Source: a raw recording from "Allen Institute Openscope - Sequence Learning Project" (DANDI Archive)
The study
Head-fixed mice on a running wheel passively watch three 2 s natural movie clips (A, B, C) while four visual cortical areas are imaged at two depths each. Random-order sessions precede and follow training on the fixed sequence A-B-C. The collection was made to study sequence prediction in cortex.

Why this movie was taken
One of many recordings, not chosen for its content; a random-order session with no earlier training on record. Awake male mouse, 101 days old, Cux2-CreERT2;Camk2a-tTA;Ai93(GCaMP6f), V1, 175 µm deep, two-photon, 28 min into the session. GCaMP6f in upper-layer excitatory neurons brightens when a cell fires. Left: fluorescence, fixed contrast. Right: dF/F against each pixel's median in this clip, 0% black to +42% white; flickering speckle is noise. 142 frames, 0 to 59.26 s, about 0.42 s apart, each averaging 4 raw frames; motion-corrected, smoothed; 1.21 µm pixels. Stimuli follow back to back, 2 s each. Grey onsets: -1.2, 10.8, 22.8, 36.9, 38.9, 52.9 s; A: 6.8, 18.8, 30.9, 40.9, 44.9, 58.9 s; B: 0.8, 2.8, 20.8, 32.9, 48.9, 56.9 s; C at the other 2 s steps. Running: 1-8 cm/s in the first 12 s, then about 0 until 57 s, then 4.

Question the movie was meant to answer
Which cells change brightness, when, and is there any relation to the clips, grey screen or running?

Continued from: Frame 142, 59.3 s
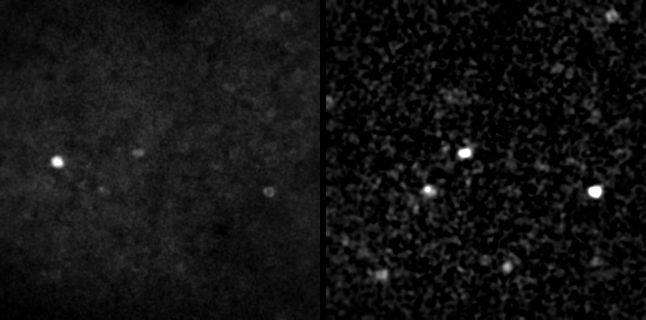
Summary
Layer 2/3 pyramidal neurons combine visual and cortical input under strong inhibition, so few fire at once; spikes admit calcium, which GCaMP6f reports until it is cleared. Here small sets of cells took turns, usually for one to a few frames, and several kept a fixed place in a clip. A central neuron fired at the end of all six Bs (2.5, 4.6, 22.7, 34.9, 50.9, 58.8 s). A neuron beside the persistently bright cell fired 0.7-1.0 s into four Bs (1.7, 3.8, 49.6, 57.6 s) and was silent in two. A far-edge neuron fired 0.3-0.9 s into nine of thirteen Cs and at no other time, and a mid-field neuron fired as five Cs ended (10.9, 14.7, 16.8, 18.9, 57.2 s). A distant neuron fired just after three of six A onsets (7.1, 31.1, 59.3 s). Grey was quieter, not silent. The bright cell burst with its dendrites at 0.8 and 51.7 s. Neuropil was raised 2-5% during the running Bs and as running resumed.

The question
The movie answers it for several cells. Clip links are strongest for late B (six of six), then early B (four of six) and early C (nine of thirteen in one cell, six of thirteen in another). Late C (five of thirteen) and early A (three of six) are less reliable but recur at the same delays. Many other cells fired once or in several clips and cannot be assigned. Grey quiets the layer (11.3, 24.0, 38.7, 53.8 s), yet cells fired at 12.6, 24.8, 39.1 and 39.9 s. Running is not needed for either B response. It went with larger ones: the central neuron rose 126-196% in the three running Bs and 21-51% in the three still ones. It cannot be separated from arousal here, and three Bs per state are few.

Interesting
1. Single neurons mark early and late moments of the same 2 s clip before any recorded sequence training, so the layer already carries clip time. In other work V1 responses to natural movies are sparse episodes fixed in time but variable in gain (PMC8397750). I am confident of the timing, less of the image feature. Shuffling or reversing each clip's frames would test whether features or elapsed time drive it.

2. State changes the set of cells as well as their gain. The central B neuron responded more during running, while a distant neuron fired at the end of every still B (43-69%) and of no running B. Other V1 work finds cells both raised and lowered by running (PMC8967903). Neuromodulators and changed inhibition could do this; eye position, adaptation or chance could too. Confidence is moderate. Many B trials sorted by running, pupil size and gaze, then silencing cholinergic input or VIP interneurons, would separate these.

3. The persistently bright cell, probably with sensor in its nucleus, still burst with its dendrites at two unrelated clip moments. Nuclear GCaMP is associated elsewhere with disturbed calcium signalling (PMC5904127), yet this cell stayed excitable. I am confident it fired, unsure of its health. Imaging over days, a structural nuclear marker and targeted recording would test this.

